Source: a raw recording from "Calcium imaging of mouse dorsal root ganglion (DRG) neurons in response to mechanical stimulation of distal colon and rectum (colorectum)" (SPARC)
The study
The authors remove mouse colorectum with its spinal nerves and dorsal root ganglia (DRGs, T12 to S1), keep them alive in 32–34°C Krebs solution, stimulate the colorectum mechanically and then chemically, and image sensory neurons in the ganglia.

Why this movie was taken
It is one of many recordings made to find which DRG neurons respond to colorectal stimuli and where they lie. This is the L1 ganglion of a male, 26.4 weeks, zymosan group (not explained in the record). VGLUT2 neurons express the calcium sensor GCaMP6f (brighter when calcium rises); only a small share serve the colon. The stimulus, inferred from the file name, is probably graded distension, 15 to 60 mmHg; onset times are not recorded. Top: widefield fluorescence, reduced in size. Bottom: the same field, aligned, showing each spot's rise over its baseline relative to its surroundings (black none, white 6%), lightly smoothed; it hides field-wide changes, and movement, focus shifts or debris can light it up. 175 frames, 0 to 34.8 s, one kept in 12, so brief events can be missed. Scale not recorded.

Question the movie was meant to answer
Do any neurons in this ganglion change their calcium signal during the recording, and if so which, where and when?

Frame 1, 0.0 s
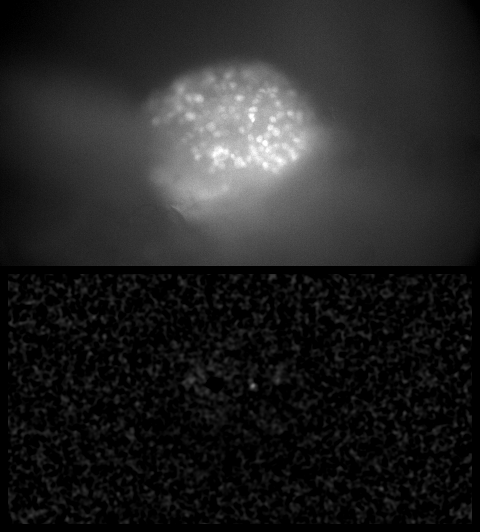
This is an L1 dorsal root ganglion, a cluster of sensory cell bodies whose axons run out to the body and in to the spinal cord. When the gut wall stretches, mechanosensitive endings of colorectal afferents depolarise and fire. As spikes reach the soma, calcium enters, largely through voltage-gated channels, and GCaMP6f brightens within a fraction of a second, then fades more slowly as calcium is cleared. Graded distension, if that is the stimulus here, should therefore pick out the few colon-serving neurons among many that serve other tissues.

The ganglion holds dozens of distinct VGLUT2 somata, densest along one margin, with a fibre-rich, cell-poor part beside them. Their steady brightness mostly reflects indicator amount, resting calcium and focus, so bright cells are not necessarily active ones. Against baseline the ganglion is largely quiet. One soma-sized spot, matching the bright central cells, is modestly raised; it could be ongoing activity, the tail of an earlier transient, or slight movement of a bright cell. A dark patch with a faint rim beside it lies below its reference level, which could mean a neuron not yet active or uneven focus. A single frame cannot decide, and no response to distension can be claimed yet.

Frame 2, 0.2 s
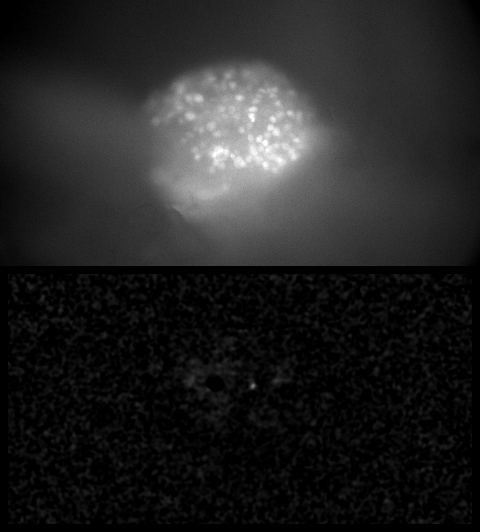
No neuron visibly starts or stops a calcium response over this fifth of a second. The soma among the bright central cells stays raised, in the same place and at about the same level, so its signal is not single-frame noise. Steadiness this brief does not reveal its cause. In a closely similar ganglion preparation, GCaMP6f in the soma usually returns to baseline within 1 to 2 s of a spike (PMC6513768), so continued firing, a lasting high resting calcium and the tail of an earlier burst would all look like this.

The low region beside it also persists, now with a smoother, rounder outline about two soma widths across. A single neuron that is quiet now compared with its own reference remains possible, because smoothing and scattered light would widen its footprint; a local focus or light change is another possibility. Its faint rim may come partly from comparing each spot with its surroundings. The other somata stay near baseline, so nothing yet indicates recruitment of colorectal afferents.

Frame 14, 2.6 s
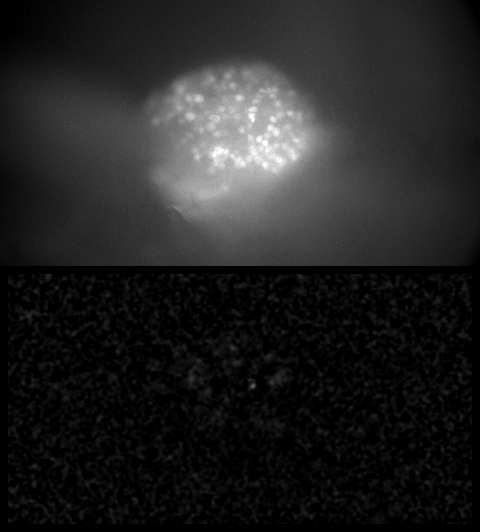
One neuron near the middle of the ganglion is starting a calcium rise. The low region lies directly over a soma that cannot be told from its surroundings at 0.2 s; its fluorescence begins to creep up at about 1 s, steepens after 2.2 s, and by 2.6 s the cell stands out as a bright ring, over a tenth brighter than before, while its neighbours hold steady. The deficit in the comparison with baseline persists to the end of the interval despite this, because the cell's reference level includes later, brighter activity.

The ring is one continuous outline, which suggests that the indicator in the cytoplasm of a single cell is brightening around a dimmer nucleus, from which GCaMP6f is largely excluded. Firing that drives calcium entry faster than clearance would explain a slow start followed by acceleration; a focus change is unlikely, since adjacent somata stay as they were. Distension could be the trigger, but its timing is unknown.

The raised central soma is nearly unchanged after two seconds, so a decaying single burst is now less likely than sustained activity or high resting calcium.

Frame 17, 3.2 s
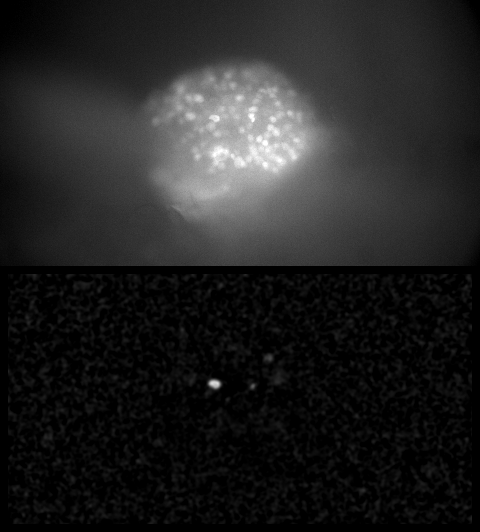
The central neuron is now in a steep calcium rise. Its fluorescence roughly doubles and then more than doubles its gain in six tenths of a second, and by 3.2 s the whole soma is about a third brighter than at rest, with the edge still slightly ahead of the centre. The cell keeps its place while most neighbours stay flat, so calcium entry explains this better than movement or a focus change. The climb has no visible steps, as expected if spikes come too fast to separate; in a similar preparation GCaMP6f resolves single spikes only up to about 4 Hz (PMC6513768), and a slower, non-spiking calcium entry would also look smooth.

The rim leads the centre, as expected if calcium enters across the plasma membrane and spreads inward, although a dimmer nucleus would give much the same picture.

A second soma, in the arc of cells beyond the steady raised cell, brightens weakly from about 2.8 s, by around 2%. It is small but exceeds the local noise, so it is a possible responder. The steady cell has not joined the rise. Near-coincident onsets could reflect a shared stimulus, but do not show that either neuron serves the colon.

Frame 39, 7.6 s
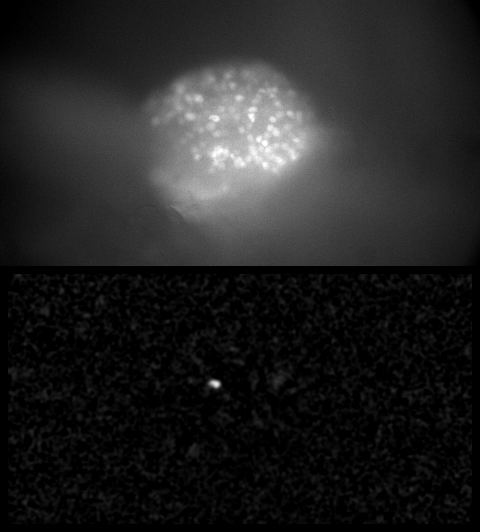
The central neuron reaches its calcium peak by about 3.4 s, holds it for about two seconds, then starts a very slow decline. At its peak the soma is nearly 40% brighter than before, far beyond the 6% scale. By 7.6 s it still keeps close to nine tenths of that gain. In similar DRG somata GCaMP6f usually returns to baseline within 1 to 2 s of a spike (PMC6513768), so the calcium itself must be staying high: either firing continues and entry nearly balances clearance, or the cell is clearing its load unusually slowly.

The narrower and the wider end of the soma rise and decline together, so the signal behaves as one cell rather than two neurons with separate time courses.

The weak second soma makes another small bump near 4.4 s and is then lost, so it remains a possible responder with brief, few-spike activity. The steadily raised cell dims by roughly a sixth while the cell touching it stays constant, which points to falling calcium in that neuron rather than tissue movement. No wider recruitment appears.

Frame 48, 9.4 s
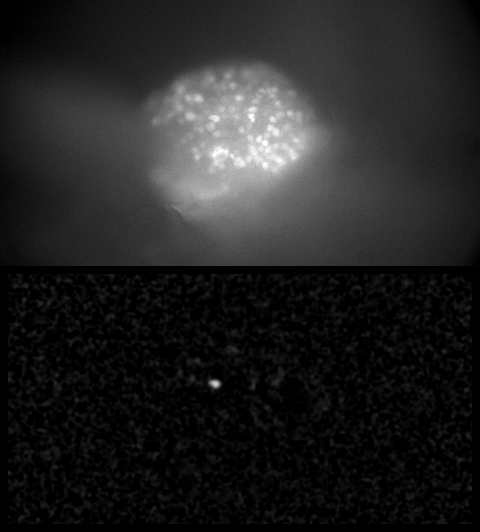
The central neuron keeps its calcium high, losing almost nothing, and remains the ganglion's one clear responder. It still has nearly nine tenths of its peak gain at 9.4 s, about eight seconds after the rise began. GCaMP6f alone would follow a sharp fall in calcium much faster than this, so calcium in the soma is still elevated. The cell may be firing at a sustained or slowly adapting rate, as many stretch-sensitive afferents do during a held stimulus. Alternatively, firing may have stopped while mitochondria that took up calcium release it back slowly, prolonging the tail. The signal cannot separate these without spike recordings or a known end to the stimulus.

The soma's uneven brightness barely changes as it dims, as expected for a fixed feature of the cell, such as its elongated shape. Faint patches elsewhere come and go at noise level, so no further neurons are convincingly recruited.

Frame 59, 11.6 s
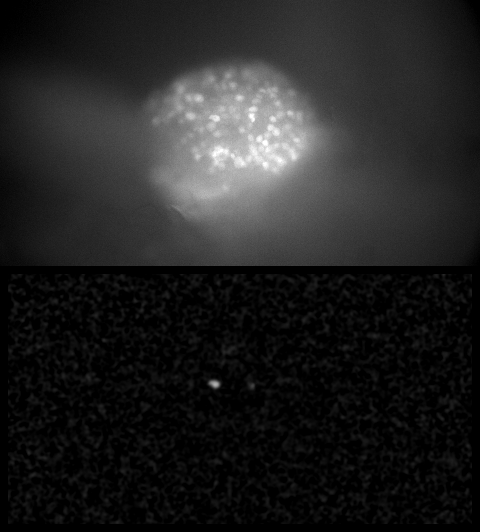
A second neuron may be starting a weak calcium rise while the central responder keeps recovering. A soma-sized spot among the bright central cells emerges from the noise at about 10.4 s, is clearer by 10.8 s and persists to 11.6 s at roughly a quarter to a third of the scale. It lies at or very near the cell that was raised early in the recording, so that cell may be becoming active again. Sparse firing could produce so small a rise, as could a higher-threshold afferent only now being recruited by growing pressure. Because the cells there are bright and packed, a slight shift could look similar, so it remains a candidate.

The central neuron dims only a little further and keeps its uneven outline, still well above baseline more than eight seconds after onset. This smooth decline fits slow clearance or adapting discharge, with no sign of a fresh burst. The other somata stay quiet, so activity remains very sparse.

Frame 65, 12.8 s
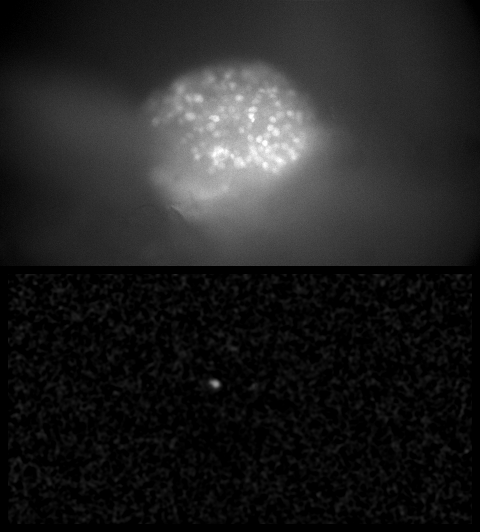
The central neuron still holds most of its calcium signal, and the weak second candidate fails to develop into a response. The central soma slips only slightly and keeps about four fifths of its peak gain at 12.8 s, with no step or rebound. Almost twelve seconds after onset its calcium is clearly above rest, through continuing firing, slow release from internal stores or slow extrusion.

The two ends of the soma lose signal in the same proportion, so one part is not recovering sooner than the other. That favours a single elongated cell over two touching neurons that fire independently.

The candidate among the bright central cells weakens from 11.8 s, flickers, and is barely above noise by 12.8 s. A few spikes followed by clearance could explain that, and it argues against an afferent being steadily recruited by growing pressure. The change is small, so local brightness noise is not excluded.

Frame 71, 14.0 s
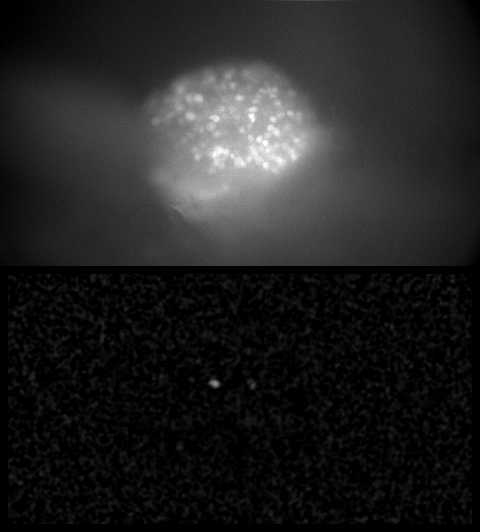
The central neuron declines only slowly, while the weak candidate among the bright central cells comes back. The central soma keeps nearly four fifths of its peak gain, falling smoothly and without a new rise, about thirteen seconds after its calcium began to climb. Sustained firing that roughly balances clearance, or slow release of stored calcium, would both leave it this high. The soma looks elongated throughout, as a single cell of that shape would.

The candidate is barely above noise at first, shows faintly from about 13.2 s and is clearest at 14.0 s. The two touching parts of its signal match a tight pair of very bright somata, but in the fluorescence only the smaller, lower cell brightens measurably, while the larger neighbour above the pair stays constant. Intermittent spikes in the lower cell would explain its return, and a shared tissue shift would not. The rise is still only about a tenth of that cell's own brightness above its surroundings. The other somata show no convincing response.

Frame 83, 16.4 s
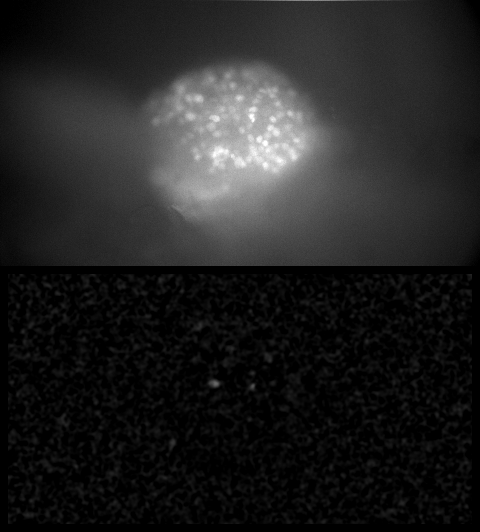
The central neuron remains strongly raised, while the weak candidate among the bright central cells now holds its signal. The central soma keeps about three quarters of its peak gain at 16.4 s, some fifteen seconds after onset, with no fresh rise. Calcium that stays this high needs either continuing entry or unusually slow removal; a short burst followed by ordinary clearance would be over by now.

The candidate stays visible throughout as one compact spot over the lower of the paired somata, and that cell holds its higher brightness to the end. Low-rate firing in that one cell is possible, making joint activity of the pair less likely.

Several faint patches appear elsewhere at 16.4 s. One is the weak soma that brightened near 3 s, in the arc beyond the central cells, which could be a second brief bout of a few spikes. The ganglion does not move sideways at this time, so a tissue shift does not explain the patches, although a small focus change could. None of them is confirmed.

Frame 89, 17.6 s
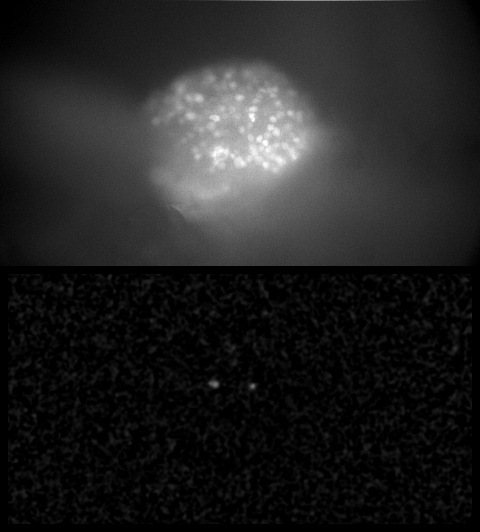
The small candidate among the bright central cells keeps its calcium at a steady, raised level as the ganglion's other faint signals fade. Against its surroundings it now stands nearly as clear as the central neuron, but its own fluorescence is flat across this interval, so this is a held level and not a further build-up. It lies over the lower of the paired cells, keeps a fixed position, and its neighbours stay constant, so displacement does not explain it. Tonic low-rate firing that balances clearance would give a plateau of this kind.

The patches elsewhere sink back towards noise, including the weak soma in the arc beyond, which suits a brief transient of about a second.

The central neuron changes little and keeps almost three quarters of its peak gain. Continued firing or slow calcium release from stores could hold it there, but the interval is too short to call a plateau. No other soma shows a lasting response.

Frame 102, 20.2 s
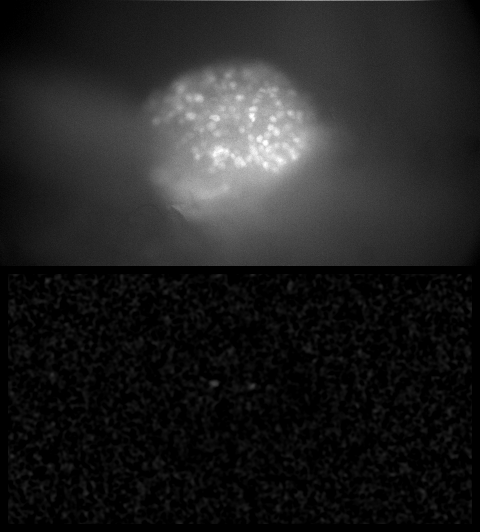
Both active-looking cells lose a little signal, so neither shows renewed firing. The central neuron still keeps about 70% of its peak gain some nineteen seconds after onset. Its decline is so slow that it is better described as sustained high calcium than as a tail nearing its end; ongoing firing, slow extrusion or release from stores could each contribute.

The candidate among the bright central cells stays compact until about 19 s, then begins to dim. Because the touching somata keep their brightness, a focus change or local displacement is unlikely, and falling calcium in that neuron fits better. Slower firing after a period of tonic activity would produce such a fall, but the change is still small and the movie does not report spikes. Its decline beside that of the central neuron does not show a common stimulus ending. No other soma is recruited.

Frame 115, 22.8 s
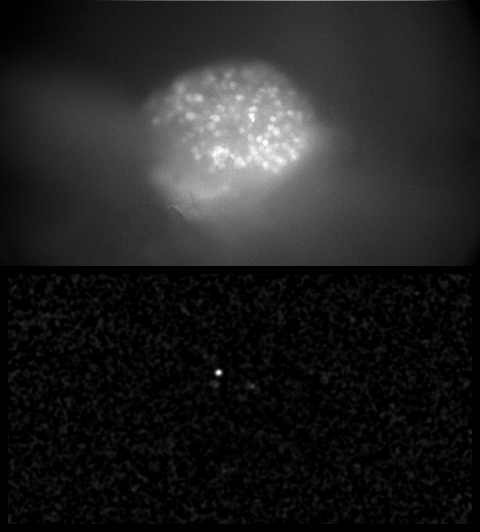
A second neuron is now in a strong calcium rise, beside the first responder and separate from it. Its signal emerges at about 20.4 s, stays weak through 21.8 s, then climbs steeply from 22.0 s and passes the 6% limit by 22.8 s. It keeps a fixed position while its neighbours stay flat, so drifting debris or tissue shift is unlikely. The active profile is about half as wide as the first neuron and sits at the edge of a faint, rounder soma, so it may be a small-diameter neuron or the exposed part of a deeper one. Slow then accelerating entry suggests a few spikes followed by faster firing. A higher-threshold afferent recruited as pressure grows would fit the delay of about nineteen seconds after the first neuron, but spontaneous firing is also possible.

The first neuron stays at about 70% of its peak gain and does not rise with the second, which argues against scattered light from one cell. The candidate among the bright central cells is slightly dimmer than at its earlier plateau, with no new rise.

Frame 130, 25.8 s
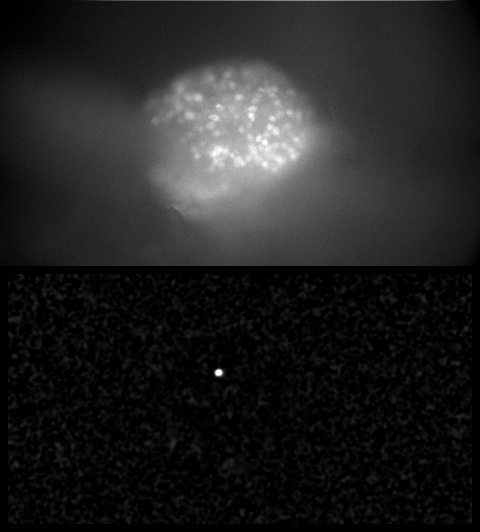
The second neuron accumulates calcium in surges and is now the ganglion's most changed cell. Its fluorescence dips near 23.6 s, jumps at 24.2 s, sags again by 24.8 s and climbs once more to a high from 25.2 to 25.8 s, all hidden above the 6% limit. Its profile, inconspicuous at 22.8 s, is now small, bright and in the same place, which strongly favours a real response over drifting debris. Repeated bouts of spikes, each adding calcium before the last is cleared, fit this better than one burst.

The candidate among the bright central cells is now losing calcium signal in earnest. It dims by about a third of its brightness above its surroundings, while the somata beside it hold steady, so this is a change in that neuron and not a focus shift. Slowing of a tonic discharge is one explanation.

The first neuron drops below its reference level, but it has not recovered: its soma still keeps over 60% of its peak gain. Faint patches in the cell-poor part match no somata and probably reflect slight tissue movement, which begins near the end of the interval.

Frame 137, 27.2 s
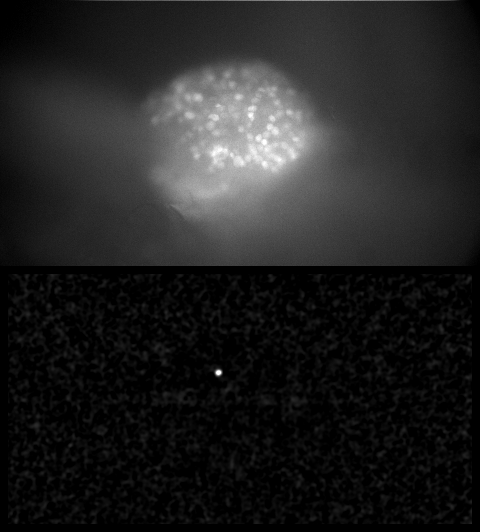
The second neuron has passed its calcium peak and is starting to recover. Its soma still reaches the 6% limit at the core, but the clipped area shrinks steadily from about 26 s to 27.2 s, and in the fluorescence itself the cell loses over a third of its gain.

Clearance by membrane pumps and uptake into stores now probably outpaces entry. Firing may have slowed through adaptation, or stopped as a stimulus eased. The fall is gradual, with no step or rebound to suggest a fresh burst.

The small cell among the bright central somata goes on dimming, to about half of its earlier brightness above its surroundings, and the touching neurons do not follow. The tissue slides sideways by a fraction of a soma width here, but the dimming began before that slide, so falling calcium in this neuron remains the better explanation.

The first neuron shows no new rise, yet it stays about 60% above rest relative to its peak, so its raised calcium overlaps the second neuron's response. No other soma is convincingly recruited.

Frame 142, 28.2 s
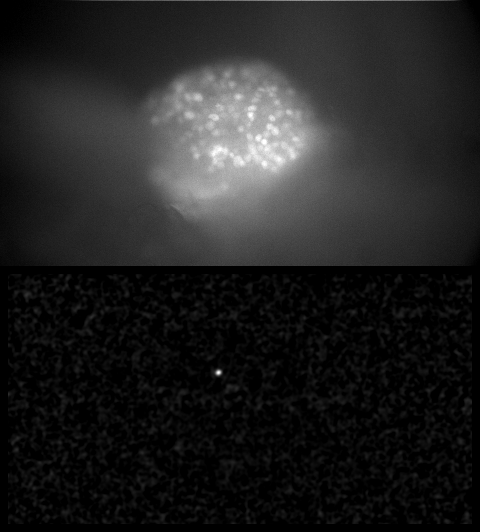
The second neuron goes on clearing calcium, and firing has probably slowed or stopped. Over this second the part of its soma at the 6% limit shrinks to a small central point while the edges dim, so the true peak is now close to that limit rather than hidden far above it. The fall is smooth, with no step back up, so there is no sign of a new burst large enough to offset removal by pumps and uptake into stores. The signal stays centred on the same soma, as expected for calcium recovery rather than tissue shift.

The cell remains strongly above rest more than seven seconds after onset, so either sparse residual firing or slow release from stores could still be contributing, as in the first neuron.

A faint patch a short way from this soma hovers barely above noise. It could be slight movement or a small remainder of neighbouring activity, but it is too weak to count as recruitment. The other somata stay quiet.

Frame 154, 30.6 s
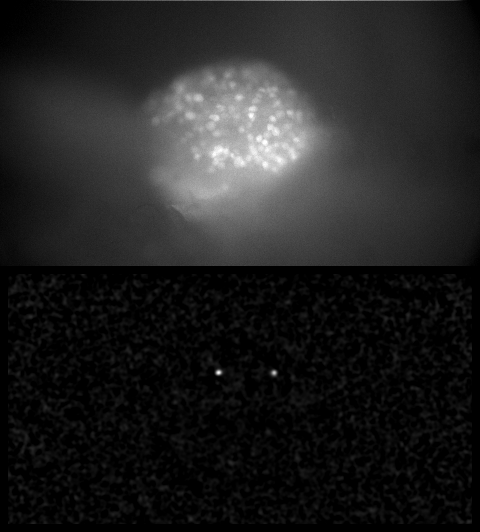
A third neuron is probably being recruited, while the second stops recovering and holds its calcium high. On the far side of the bright central cells, a small, compact signal beside a steady visible soma first shows faintly at about 29.0 s and climbs to well over half of the 6% scale by 30.6 s. It keeps rising while nearby somata remain quiet, which favours repeated spikes adding calcium faster than it is cleared. The tissue is displaced by less than a pixel at this time, but a shift would not pick out one spot and keep strengthening it. A higher-threshold colorectal afferent or spontaneous firing could explain this late onset; the stimulus timing is unknown.

The second neuron dips slightly at 28.6 s, then regains the scale limit by 29.0 s and stays near it, at around 40% of its peak gain. Its smooth recovery therefore did not continue: residual or renewed spikes may be balancing clearance, although slow store release could also contribute.

The small cell among the bright central somata settles at a new, lower level, about 40% of its former brightness above its surroundings. The first neuron levels off near 60% of its peak gain.

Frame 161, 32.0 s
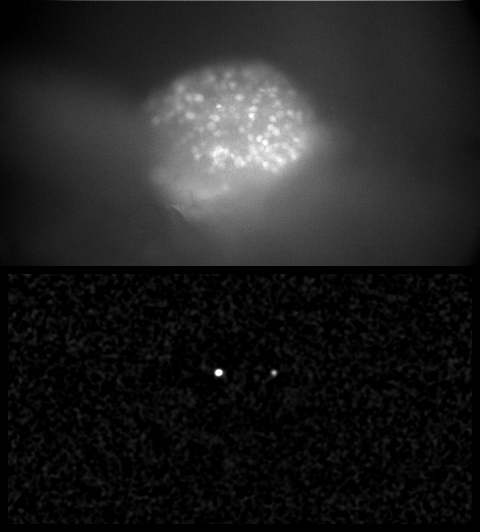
The second neuron is firing again, strongly enough to restart its calcium rise. Its signal slips slightly until about 31.0 s, then climbs steeply from 31.2 s, and by 32.0 s it exceeds its earlier peak. The same cell, inconspicuous in the raw image at 30.6 s, is distinct again. Slow store release alone should give a smooth tail, so a fresh burst of spikes, perhaps amplified by calcium-triggered store release, fits this second rise better. The partial recovery before it suggests firing in bouts, as a stepped or pulsating stimulus might drive, although intrinsic bursting is also possible.

The third neuron peaks from about 31.2 to 31.4 s and has lost about a third of its gain by 32.0 s, so this spike train was probably short. The tissue has slid back to its earlier position by now and the third neuron's signal outlasted that slide, so it is not a movement effect. The two cells now move in opposite directions, which argues against a shared focus shift. The first neuron stays level, still well above rest, and the other somata are quiet.

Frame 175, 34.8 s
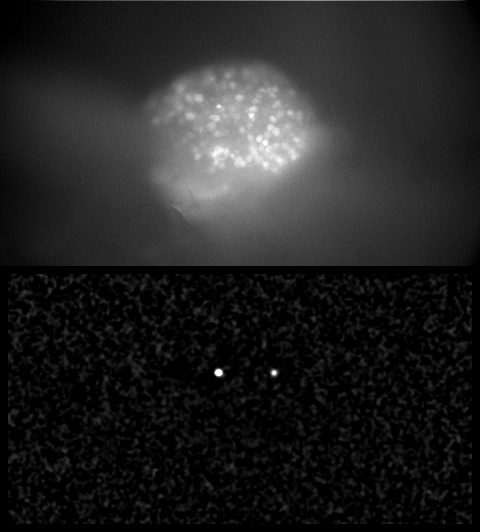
The third neuron resumes firing while the second keeps adding calcium, so the recording ends with both still active. The third sinks to about half of its gain by 32.4 to 32.6 s, then climbs again from about 33.2 s and ends slightly above its first peak. A second rise in the same compact place makes it a convincing responder. The second neuron, hidden by the scale limit, continues upward to its highest level near 34.2 to 34.6 s, so entry still outpaces clearance and spiking is probably sustained.

The two cells' renewed rises begin about two seconds apart, so one pressure pulse driving both equally is unlikely; different thresholds or intrinsic bursting could separate them.

Overall, three neurons show calcium rises, beginning near 1, 20.4 and 29.0 s, amid dozens of largely quiet somata. The first never returns to rest and still holds about 60% of its peak gain. A fourth, among the bright central cells, goes the other way, losing more than half of its brightness above its surroundings between about 19 and 29 s and staying low. Such sparseness suits a ganglion with few colon afferents, but without stimulus timing their link to distension stays unproven.

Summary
Colorectal afferents turn gut-wall stretch into spikes. Spikes reaching the soma in the ganglion admit calcium, GCaMP6f brightens, and pumps and stores then clear the calcium. Here, dozens of VGLUT2 neurons stay near baseline while four somata change. The first, near the middle of the ganglion, creeps up from about 1 s, climbs steeply after 2.2 s to nearly 40% above its starting brightness by 3.4 s, declines slowly from about 6 s, and levels off still holding about 60% of its gain at the end. The second, small and beside it, appears at about 20.4 s, climbs in surges from 22.0 s to a high near 25.5 s, partly recovers, then rises again from about 31.2 s to its highest level. The third, beyond the bright central cells, appears at about 29.0 s, peaks near 31.3 s, dips, and rises again from about 33.2 s. The fourth, the lower of a bright central pair, starts high and loses more than half of its brightness above its surroundings between about 19 and 29 s. Repeated spiking probably drives the rises; the fall probably reflects calcium dropping as tonic activity slows.

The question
Yes. Three neurons raise their calcium signal and one lowers it, and the movie answers which, where and when for them. The first is seen at 3.2 to 34.8 s in the fluorescence itself; it fades at about 24 s only in the comparison with baseline, because its reference includes its own raised state. The adjacent second is seen at 22.8 to 34.8 s and the third at 30.6 to 34.8 s. The fourth is plain when 17.6 s is compared with 28.2 s or later; touching cells hold steady, so movement or focus is unlikely. A weak soma in the arc beyond the central cells brightens briefly near 3 to 5 s and 16.5 s and is a possible fifth. Brief events may be missed. Whether distension caused any of this is not answered: stimulus timing is unknown. In a closely similar preparation, distension was applied as 5 s steps and GCaMP6f usually returned to baseline within 1 to 2 s of a spike (PMC6513768), so the first neuron's long elevation is not just indicator decay.

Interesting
1. The first neuron stays raised for over thirty seconds, whereas the second and third rise in bouts. This could reflect sustained versus bursting discharge, different calcium handling, or a first cell that is depolarised or overloaded rather than stretch-driven. I am confident of the difference, not its cause. Recording spikes alongside GCaMP6f during timed pressure steps, with mitochondrial uptake blocked in some trials, would test it.

2. The first and second neurons lie close together, but the second starts about nineteen seconds later. Shared peripheral territory, local cross-excitation through satellite glia, or chance could explain this. Confidence is low with one pair. Repeated stimulation, gap-junction block and retrograde tracing from the colon would help.

3. The fourth neuron falls while others rise. Its discharge may have been tonic and then stopped, or its calcium may have been high for another reason and finally cleared. A search for rises alone would miss it. I am fairly confident of the fall and unsure of the cause; a longer recording before any stimulus, with spikes recorded from that cell, would decide.

